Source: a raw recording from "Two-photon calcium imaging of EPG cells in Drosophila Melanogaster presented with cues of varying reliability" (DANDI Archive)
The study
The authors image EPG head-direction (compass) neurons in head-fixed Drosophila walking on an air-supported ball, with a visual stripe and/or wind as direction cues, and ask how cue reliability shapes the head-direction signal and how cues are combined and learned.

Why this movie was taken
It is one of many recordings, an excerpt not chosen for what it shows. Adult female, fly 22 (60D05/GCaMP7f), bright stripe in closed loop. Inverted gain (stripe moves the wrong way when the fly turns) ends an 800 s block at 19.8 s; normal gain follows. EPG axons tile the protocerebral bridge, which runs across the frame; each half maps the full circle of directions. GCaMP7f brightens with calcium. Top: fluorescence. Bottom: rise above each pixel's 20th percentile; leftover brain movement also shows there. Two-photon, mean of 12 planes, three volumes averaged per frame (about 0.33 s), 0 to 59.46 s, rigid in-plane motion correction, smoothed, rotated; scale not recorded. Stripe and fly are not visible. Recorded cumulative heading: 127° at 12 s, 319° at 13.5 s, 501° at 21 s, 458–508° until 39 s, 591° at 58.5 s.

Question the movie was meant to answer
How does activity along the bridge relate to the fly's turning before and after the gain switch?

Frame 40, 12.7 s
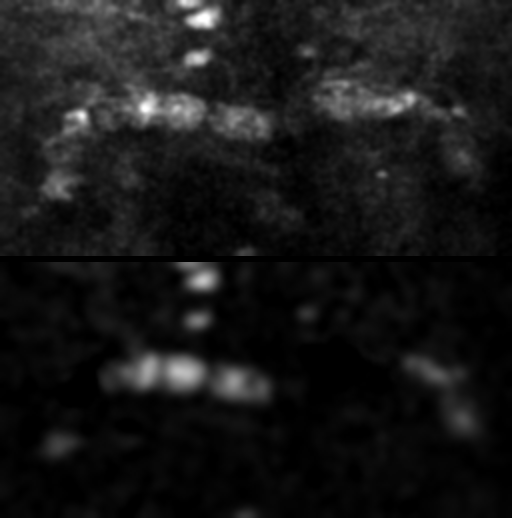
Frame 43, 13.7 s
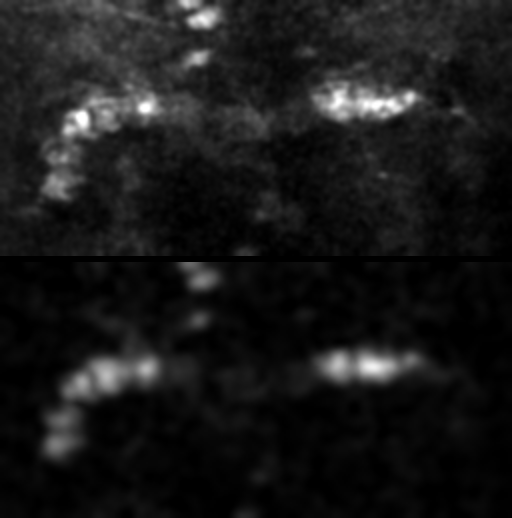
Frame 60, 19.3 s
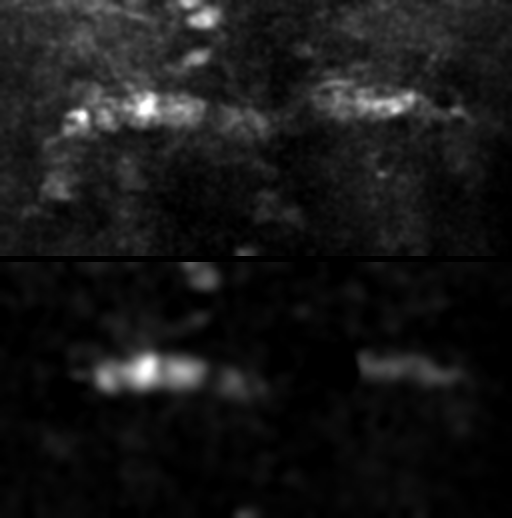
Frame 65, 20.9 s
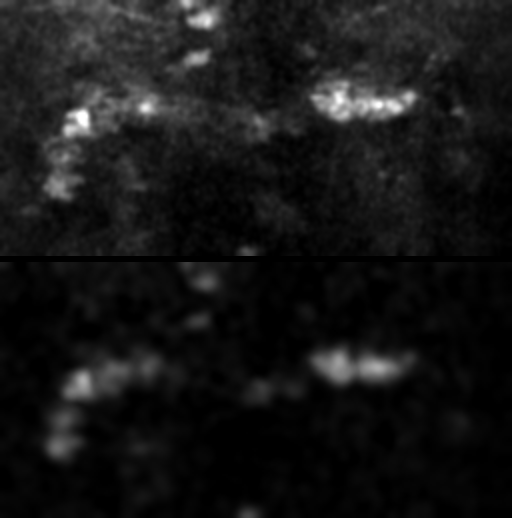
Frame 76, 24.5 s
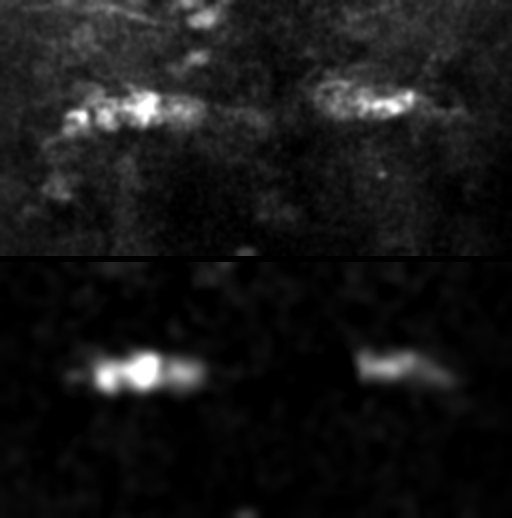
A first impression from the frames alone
Compass moves opposite to the fly by nearly the same amount, during a turn, while dim and broad. At 18.6 s both copies are dim and spread along most of one half; by 19.3 s activity is concentrated again, farther back. The notes measure about -95° for the bump while recorded heading rises 105° (18 to 19.5 s). This is a substantial turn in which the bump did not follow the fly, an exception to the summary's rule. Near-equal and opposite motion is what a bump briefly captured by an inverted stripe would show, if the gain was close to -1 (magnitude not given). The dimming also occurs while heading changes fast, against the idea that amplitude simply follows turning. Inference: self-motion and visual input nearly cancel, the bump weakens, and vision wins for about a second.

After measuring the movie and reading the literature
Compass briefly moves against the fly's turn
In one of four large turns recorded while a visual landmark moved the wrong way, a fly's internal compass swung about as far in the opposite direction to the turn, as following the landmark would predict, but landmark position was not available to test this and the weakening at that moment looks mostly like a fast move caught in averaged frames.

The cause could not be tested: stripe position, full-rate heading and single volumes are missing. One test weakened the reading: the stripe predicts the bump better than heading in only 2 of 13 inverted intervals.

EPG neurons keep a bump of activity that normally turns with the fly. Here the stripe first moves the wrong way with gain exactly -1, so vision and self-motion ask for opposite moves.

What is seen: from 18.0 to 19.5 s both copies of the bump move about -95° while recorded heading rises 105° (-101° by a second estimator). This is 1 of 4 large turns in this part; the other three follow heading. The opposition holds if the bump lags heading by 0.3 s (-91°) but not 0.6 s (+14°). At every lag tried, the bump falls far short over 18-21 s: -57 to +90° against 173°. Lag correlation favours 0 to 0.3 s. Brain shifts are at most 0.4 px and no frames repeat. A hidden forward lap is unlikely.

In six flies, opposed turns make up 13 of 36 large turns in inverted gain and 0 of 36 in normal gain. Without a threshold on bump movement it is 15 against 3 of 36. Two flies show none; by fly, p is 0.06. Nine of the 13 come from two flies early in the block, the case the paper describes. Late in the block, leaving out this fly, it is 3 of 16, all in one fly.

What is inferred: brief capture by the stripe, about 50%. The size of the move fits, and no other inverted interval has a backward move beyond 80°. But the bump also moves at least 50° in 5 of 9 intervals with little net turning, and misses heading by about 150° once under normal gain. Loose anchoring is at 30%, and sampling or lag at 15%.

Averaging three volumes, with slow calcium decay, could produce most of the dim, broad look: frame 58 is 0.44 of frame 57 plus 0.40 of frame 60, R2 0.90. A small real dip is possible. Averaging 12 planes should not move both copies together; out-of-plane motion was not measured. Heading samples 1.5 s apart could hide a short back-turn. The clip is the end of an 800 s block, so how often this happens is unknown. Opposed turns are not dimmer than followed turns (all p > 0.45), so cancellation weakening the bump is not supported.

The nearest paper opened is the source: it reports bumps tracking the inverted cue in some flies, and unpredictable bumps early in learners. Left over is one short episode within a mostly heading-following set of large turns.

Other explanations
1. Loosely anchored compass that drifts or jumps under cue conflict, unrelated to stripe position (about 30%). For: 5 of 9 low-turn inverted intervals move at least 50°, one +150°; a mismatch of about 150° also under normal gain at 51-52.5 s; the paper calls bump motion in learners 'generally unpredictable' early in the block. Against: this needs a -200° mismatch, the largest of the 13 (next largest +123°).
2. Coarse heading samples plus calcium or clock lag hiding a quick back-turn (about 15%). For: the sign is lost at 0.6 s lag; repeated bump excursions shorter than 2 s are undersampled by 1.5 s headings. Against: lag correlation favours 0-0.3 s in this movie, and the 18-21 s shortfall remains at all lags tried.
3. Forward lap through edge glomeruli, +265° (about 3%). Against: edge templates get weights 0.00-0.05 at frames 58-59, and a real lap at 12.1-12.7 s lights the edges. For: a weak edge rise in frame 57 (weights 0.07-0.22 for 300-60°, 0.44 for a 270° template).
4. Brain movement or processing (about 2%). Against: a check and both copies moving together. Out-of-plane motion was not measured.
5. For the dimming alone: within-frame motion. Pooled vector strength falls with bump speed, 0.59 to 0.27 in inverted and 0.58 to 0.38 in normal gain. Against blur as the whole account: fast frames usually have bridge totals at or above local median, frame 58 has 0.88, and its relative amplitude is below all 24 other fast frames of this movie (6th percentile of 69 in all movies), so a small real dip is possible.

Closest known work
Nearest: PMC12321575 (opened, passages). Same: bump moving against the turn under inverted gain. Differs: reported as sustained behaviour of a fly or block. Left as new: one 1-2 s episode in a fly whose other three large turns follow heading; an unremarked detail seen once.
PMC10060160 (opened, passages): mouse thalamic HD cells; population gain covaries with reset speed and drift around cue shifts. Related to weakening during re-anchoring; differs in species and protocol, and our pooled turns show no such weakening.
PMC9729112 (opened, passages): dopamine and head-direction plasticity; schematic of bump amplitude rising with rotational speed; no inverted gain in the passages read.
PMC12724720 (opened, passages): octopamine and head-direction plasticity; passages found do not bear on this event.
PMC3866453 (abstract only, not opened): model of cue averaging in rodent HD cells under conflict.

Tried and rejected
Edge lap (weights near zero at frames 58-59, small rise at 57). Lag: 0.3 s keeps the opposition, 0.6 s removes it, so lag is reduced, not rejected; best lag is 0 s in the main movie and flies 25 and 18, 0.3 s in flies 21 and 17, uninformative in fly 24. Motion, repeats, saturation. Amplitude following bump speed in this clip (rho about 0; vector strength falls with speed under normal gain, rho -0.38). Dimming as a marker of opposed turns (not different). Stripe-locked frame for the whole inverted part (2 of 13 intervals, R 0.29). A check ended in an error after the cross-fade fits; rerun as a check.

